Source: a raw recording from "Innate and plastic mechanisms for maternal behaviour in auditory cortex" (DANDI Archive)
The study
The authors image calcium in excitatory or inhibitory neurons of the auditory cortex of female mice while playing pure tones, recorded pup distress calls, or calls morphed to be faster or slower. They ask how much cortical sensitivity to pup calls is innate, and how experience with pups and oxytocin shape it.

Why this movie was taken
It is one of many recordings made before and during co-housing with a mother and litter, with retrieval tested every 12 hours. This virgin female (C57BL/6) had just begun to retrieve pups. Pure tones in half-octave steps were played, but sound times are not stored. In vivo two-photon imaging of a calcium indicator (type not recorded) in inhibitory neurons; a cell brightens as calcium rises with firing. One grey panel, 232 frames about 0.26 s apart, 0 to 59.14 s, cut from raw frames 822-1055 of 1450. Each frame is a centred running mean of 3 frames (0.8 s), lightly smoothed, so brief changes are blurred. Contrast is fixed; motion and bleaching are not corrected. The scale is not recorded and the picture may be rotated or mirrored. The clip was not chosen for its content and may be uneventful.

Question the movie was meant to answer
Which inhibitory neurons, if any, change brightness during the tone session, when, and do they do so together or separately?

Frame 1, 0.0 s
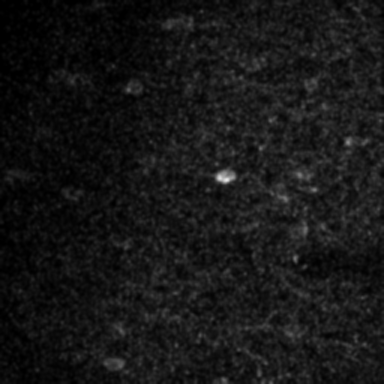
This is a thin optical section through the auditory cortex of a living mouse, in which inhibitory interneurons carry a calcium indicator. When such a cell fires, calcium enters through voltage-gated channels and the indicator brightens, then fades over a second or so as pumps and buffers clear the calcium. In other auditory cortex work, tones excite interneurons through thalamic and local excitatory input, and their GABA release limits how strongly and how long neighbouring pyramidal cells respond. Subtypes differ in tuning and timing, so this sparse, mixed population could respond together or cell by cell. The question matters here because this virgin has just begun retrieving pups, when inhibition may be shifting.

At the start, one oval soma is far brighter than the rest, which suggests high resting calcium or recent firing, though heavy indicator expression or an unhealthy, calcium-loaded cell would look the same in a single frame. A few other somata are dim, some as rings with darker centres, as expected when indicator is kept out of the nucleus, so they are probably near baseline. Fine threads among them are probably dendrites or axons. Only change over time can separate activity from expression, and tone times are unknown.

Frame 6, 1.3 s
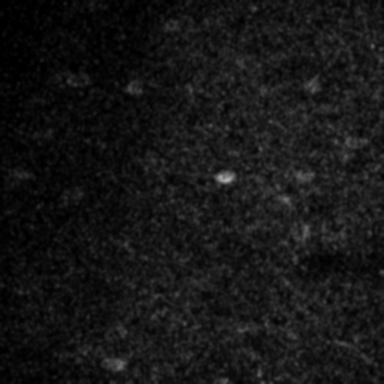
No interneuron shows a clear calcium transient in this interval. Instead, the tissue has probably shifted slightly in depth, as the brain does with breathing or body movement in an awake animal. Several cells change outline rather than simply brightening: one soma near the dim left side resolves into a ring, another gains a short oblique process, and a bright spot at the far side gives way to a fainter ring. Different stretches of thin neurite also come into view as others fade, which firing alone would not readily explain.

The brightest soma holds its signal for about a second, then looks modestly dimmer in the last frame. Calcium clearance after earlier firing could do this, but so could the focal plane moving off its brightest part, so this small drop is not yet evidence of activity. Its persistent brightness while its neighbours stay dim still fits either sustained calcium or strong expression.

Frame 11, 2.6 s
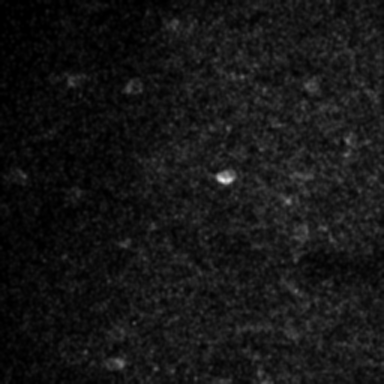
The brightest interneuron regains its signal at about 2.0 s and holds it to the end of the interval, but a change of optical plane explains this better than new firing. As it brightens, its profile becomes deeper, with a bright lower rim and a duller interior, so a different slice of the soma is probably being sampled. Around the same moment, a long thin neurite near the lower edge drops from view, a soma in the dim upper-left part of the field opens into a clearer ring, and a faint cell toward the far side turns from a flat oval into an upright patch. The cell's earlier dimming therefore looks more like focus than calcium clearance.

A small calcium rise in this one cell could still be hidden in the shift. The other somata show no shared rise: some sharpen while others fade, so there is no sign of a population-wide response here.

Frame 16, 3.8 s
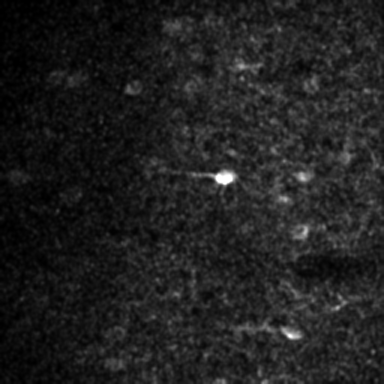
The interneurons show their first candidate shared calcium rise, alongside another probable shift in depth. From about 3.1 s the neuropil brightens across the better-lit side. By 3.3 s the brightest soma, a neighbour level with it and a ring-shaped cell below that neighbour are all brighter, and they stay so to 3.8 s. A dark gap, probably a blood vessel, stays dark as the tissue around it brightens, so the added signal seems to come from indicator-filled tissue rather than stray light.

Focus is changing too. The brightest cell reveals a long dendrite-like process, a second cell near the lower edge turns from a vague patch into a sharp, bright soma by 3.6 s, and the lower-left soma fades. Firing could light up dim processes, but would not explain that fading so simply. Body movement could do both, since in other studies it displaces the brain and arousal recruits some cortical interneurons. A tone response is equally possible; whether the signals decay while the cells keep their shape will help decide.

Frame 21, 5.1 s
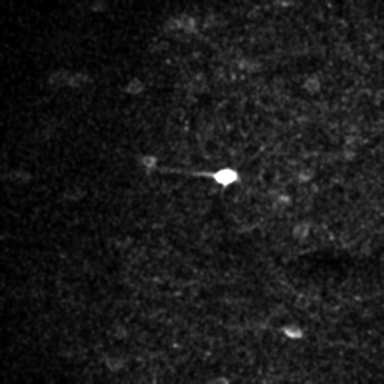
The shared rise is now fading, but two interneurons do not fade with it. From 3.8 to 5.1 s the neuropil dims gradually, as do the neighbour level with the brightest cell and the ring-shaped cell below it. Calcium clearance after a brief burst of activity could take about this long. Neuropil pools signal from many fine processes, so its smooth decline is the better hint of real activity. Some somata fail the shape test, however: the ring blurs into a faint, filled patch, and the branched neurite beyond the vessel and the lower bright cell's dendrite fade, so the focal plane is probably drifting too.

The lower bright cell stays near its peak from 4.1 to 4.9 s, about four times its level before 3 s, and has only begun to dim at 5.1 s with its outline unchanged. That makes it a good candidate for somatic calcium entry. The brightest soma looks broader and fuller, and keeps its process. Further calcium entry or a section through its wider middle could explain this, and its clipped signal hides the size of any rise. Near the far end of that process, a small ring-shaped soma emerges from about 4.6 s, probably by coming into focus; their closeness does not show a synapse.

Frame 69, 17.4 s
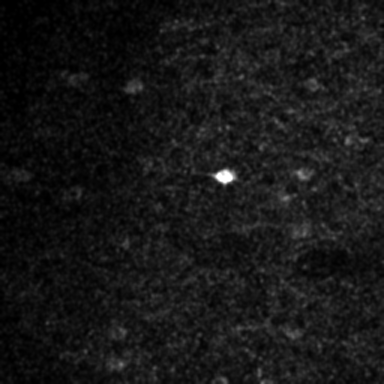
The inhibitory network's processes surge together twice, 5.4 s apart. Neuropil on the better-lit side peaks at 9.7 and 15.1 s, at 1.8 and nearly 2 times its resting level, and each time falls by half within about 0.6 s, while the vessel gains far less. A long oblique neurite above the bright soma, branches below the vessel and a short branched process near the lower edge brighten in the same places both times; the short process reaches about 3.5 and then over 4 times rest. Calcium entry from shared input, through arousal or a tone, explains the repeat well, though a repeated movement could bring back the same plane. The rise at 3.1–3.8 s lit a different set and faded more slowly.

The somata follow unevenly. A ring-shaped cell on the dim side brightens in both surges, more than the tissue around it and with its outline unchanged, so at least this cell body probably joins in. The level neighbour brightens but flattens, and the ring-shaped cell below it shows no clear rise of its own.

Other cells change separately. The lower cell, bright at 5.1 s, fades smoothly to rest by about 7.7 s while keeping its shape, as calcium clearance would predict. A soma near the top is bright until 9.7 s and dim by 10.8 s, through calcium or focus. The brightest soma stays high with shallow dips near 7.2, 11.3 and 13.8 s.

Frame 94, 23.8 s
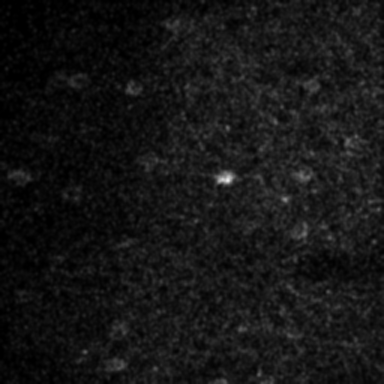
The brightest interneuron now varies largely on its own, the best hint so far of separate activity, though not proof. Its signal falls steadily from 17.4 to about 20 s, while the neighbour level with it and the ring-shaped soma near the top of the better-lit side change little until late in the fall. Calcium clearance after firing could produce this slow decline. However, its lower rim stays brighter than its upper part and its process drops from view, so a small move off the soma's centre could also contribute. These falls show that its high signal is not simply fixed by expression.

Near 20.0 s the neuropil rises weakly, by about a quarter, 4.9 s after the last surge. The timing invites comparison, but the short branched process barely changes and the same neurites do not return. A depth shift is clear at that moment: a neurite appears at the far edge, a small spot below the level neighbour swells into a diffuse patch, and by 20.5 s the bright cell's long process returns. That cell doubles to a peak at 21.5 s, so refiring and refocusing cannot be separated. It falls sharply to a low at 23.0 s as some dim somata sharpen into rings, which favours focus. No clear shared somatic rise accompanies its recovery.

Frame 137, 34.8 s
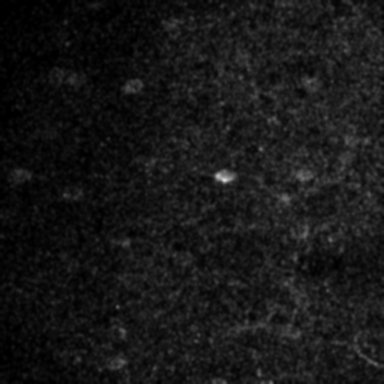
The inhibitory network's processes surge strongly again, lighting the same neurites as at 9.7 and 15.1 s. Neuropil on the better-lit side peaks at 30.5 s at about 1.75 times rest, while the vessel stays much darker; most of this has faded by 31.5 s. The 15.4 s since the last strong surge is close to three times a 5.1 s interval, so a regular external drive such as the tone schedule becomes plausible. A short, branched process near the lower edge, probably a dendrite, is the standout: it reaches about four times rest in nearly the same place. It remains visible at 31.0 s mainly because its rise is larger, since it falls by half only about 0.1 s after the neuropil.

Two ring-shaped somata on the dim side and one near the top of the better-lit side brighten more than their surroundings, so a few cell bodies may share the input. Movement may contribute: the level neighbour breaks up into bright edges and spots at 30.2 s, and the cell below it shows as a clean ring at 31.0 s. Arousal with body movement could recruit the processes and displace the brain together.

The brightest soma follows its own course. It doubles by 25.3 s without a neuropil surge and declines until 29.2 s; it then dips near 31.2 s, just after the surge, and recovers by 32.3 s. A curved neurite appearing at 34.8 s is ambiguous.

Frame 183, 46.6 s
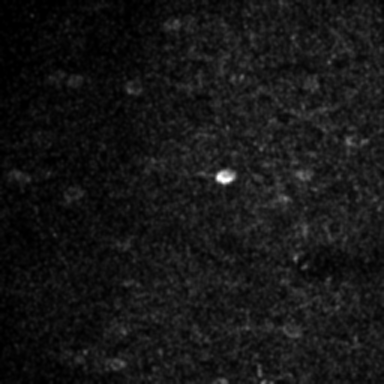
The inhibitory network's processes surge twice more, 5.1 s apart. Neuropil on the better-lit side peaks at 35.6 and 40.7 s at nearly 1.9 and 1.8 times rest, each surge over within about 1.5 s. The short branched dendrite, the oblique neurite and the branches below the vessel light up again in their former places. With 35.6 s also 5.1 s after the 30.5 s surge, this regular spacing fits input timed by the tones, or a movement each tone triggers, better than random bouts of arousal. Spacing alone cannot prove it. A ring-shaped soma on the dim side brightens clearly in the second surge but little in the first.

The brightest interneuron runs on a different course. It is at its lowest near 35.8 s, during the first surge, and roughly doubles by 37 s with its long process back in view. It then climbs from 42.2 s to a filled, clipped peak at 43.3–43.5 s, when the neuropil is quiet. The level neighbour roughly doubles at 42.8–43.3 s and is back near its earlier level by 43.8 s, so this is a candidate joint rise of two cell bodies, more than the processes around them. Calcium entry is plausible, but the neighbour was almost out of view just before and the ring-shaped cell below it turns patchy, so focus may contribute.

By 46.6 s the brightest soma has a duller centre inside a bright rim, probably its nucleus excluding indicator. That argues against the unhealthy state considered at the start, in which indicator often fills the nucleus (PMC9699699).

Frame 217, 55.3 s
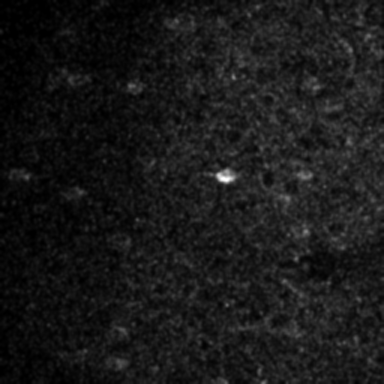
The brightest interneuron and the surrounding processes now vary out of step. At 49.9–50.4 s the neuropil on the better-lit side is about a quarter brighter than at rest and the level neighbour is also brighter, while the brightest soma is dimmer and lens-shaped. The neuropil is back to rest by 51 s. This is much weaker than the earlier surges and neither the short branched dendrite nor the same set of neurites lights up, so it may be a small response of other processes or a change of plane. The bright soma stays low until about 51.7 s, rises modestly from 52.2 to 53.8 s, dips at 54.3 s and is brighter again at 54.8 s, with no matching rise in the neighbour. Separate firing could explain this, but its changing outline and returning process mean focus could too.

At 55.3 s the neuropil is brighter again and round, roughly soma-sized dark gaps stand out, one beside the bright cell. These are probably unlabelled cell bodies, perhaps excitatory neurons, surrounded by labelled processes, though small vessels cut across would look similar. A curved neurite appearing at the same moment could be filling with calcium or coming into focus, so this moment alone is not yet a convincing network response.

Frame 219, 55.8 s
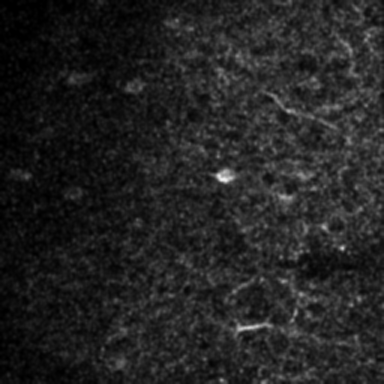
The inhibitory network's processes surge once more, and the slight neuropil brightening at 55.3 s now looks like its start. By 55.8 s neuropil on the better-lit side is about 1.8 times rest, while the vessel stays much darker. The short branched process near the lower edge, prominent at 9.7, 15.1, 30.5, 35.6 and 40.7 s, climbs from a faint trace in about the same place to become the brightest neurite. Beaded processes below the vessel, perhaps interneuron dendrites or varicose axons, and the long oblique neurite above the bright soma emerge with it. The 15.1 s since the previous strong surge is again about three times 5.1 s, so a regular drive such as the tone schedule looks more likely than chance arousal.

Cell bodies respond unevenly. The brightest cell holds steady, and the level neighbour loses its compact outline among bright neurites. Two ring-shaped somata on the dim side brighten more than the tissue around them, which fits modest calcium entry in a few cells. A depth shift could still contribute. The same set of processes returning could mean recurrent input from tones, or a body movement that each tone triggers: in other mice, pure tones alone elicit whisking (PMC13326863).

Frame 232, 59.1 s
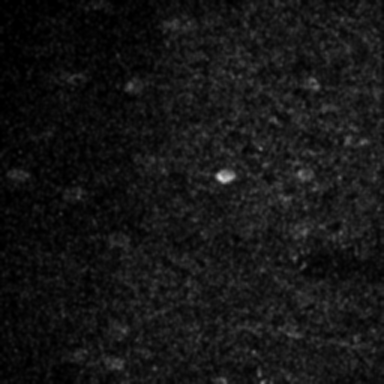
The surge in the inhibitory network's processes ends within about 1.5 s, while the brightest interneuron moves the opposite way. Neuropil dims steadily from 55.8 to 57.3 s. The short branched dendrite peaks one frame later, at 56.1 s, and falls by half only about 0.2 s after the neuropil, so it stays visible longer mainly because it rose more; a faint trace remains in place at 57.3 s. The oblique neurite vanishes by 56.8 s and faintly returns at 58.1 s without a neuropil rise, so focus contributes.

The brightest soma is brighter and fuller at 56.8 and 57.3 s, then fades through 59.1 s. It also rose after the surges at 35.6 and 40.7 s, by one to three seconds, so delayed firing, perhaps as inhibition from other interneurons lifts, is possible. Its process returns and disappears with it, and the level neighbour and an upper soma sharpen into rings, which favours refocusing.

Overall, brief shared surges of the same processes, at multiples of about 5.1 s, are the best evidence for a response paced by the tones. A few dim somata join weakly, and one bright soma varies largely on its own. Without tone times or motion correction, no single rise can be assigned to a tone, and sound cannot be separated from a movement it triggers.

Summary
Inhibitory interneurons in auditory cortex receive tone-driven and arousal-related input. Their firing admits calcium, which the indicator reports, and their GABA restrains neighbouring cells. Two patterns stand out here, both complicated by depth shifts.

First, neuropil and fine processes on the better-lit side surge together at 9.7, 15.1, 30.5, 35.6, 40.7 and 55.8 s, to about 1.75–2 times rest, and fall by half within 0.4–0.7 s. Largely the same neurites light up each time, at multiples of about 5.1 s. The same spacing appears in three other tone recordings, one from this mouse and two from another, but not in two pup-call recordings made before co-housing. The tone schedule is therefore the likeliest pacemaker. Weak rises near 20.0 and 49.9 s involve other structures. A rise at 3.6 s is slower, lights different processes and falls about a second off the rhythm, so it may be a separate event.

Second, one soma follows a slower course: a high plateau from about 3.6 to 17.5 s with shallow dips, then smaller rises near 21.5, 25.5, 37–38, 43.4 and 57 s. Sustained firing is the simplest biological reading, but focus changes contribute.

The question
The movie largely answers this. Fine processes change together, six times, in step with a regular spacing. Cell bodies are mostly separate. The brightest interneuron changes most and does not peak with the six surges. At 3.3–3.8 s it, the level neighbour, the ring-shaped cell below that neighbour and a lower cell brighten together, the best joint somatic event; the lower cell then fades, shape unchanged, by about 7.7 s. Near 43 s the brightest cell and the level neighbour rise together again. A ring-shaped dim-side soma joins most of the six surges and one near the top of the better-lit side joins them weakly. No single change can be assigned to a tone, since tone times are missing and motion is uncorrected.

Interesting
1. The surges are probably paced by tones, yet several expected moments, such as 25 and 46 s, pass without a strong one. Tuning could explain this if only some tone frequencies drive these processes. Pure tones can also trigger whisking in mice (PMC13326863), so a movement, or the plane shift it causes, could share the rhythm. Confidence is high for the rhythm, moderate for calcium entry and low for tuning. Tone times with whisker and pupil video would separate these.

2. The brightest interneuron may have sustained calcium. At 0.0, 46.6 and 59.1 s the same spots beside the vessel suggest similar planes, yet the soma is about 40% brighter at 46.6 s. It also rises one to three seconds after the surges at 35.6, 40.7 and 55.8 s, perhaps as inhibition lifts. Confidence is moderate for activity and low for the delay. A calcium-insensitive marker, or targeted electrical recording, would test it.

3. The short branched dendrite reaches 3.2–4.4 times rest in the six surges, against under 2 for the neuropil. Its decay is at most 0.2 s slower, so it looks strongly recruited rather than slow to clear. Its parent cell may lie out of plane. Confidence is moderate. Imaging that branch in three dimensions with timed tones would test it.

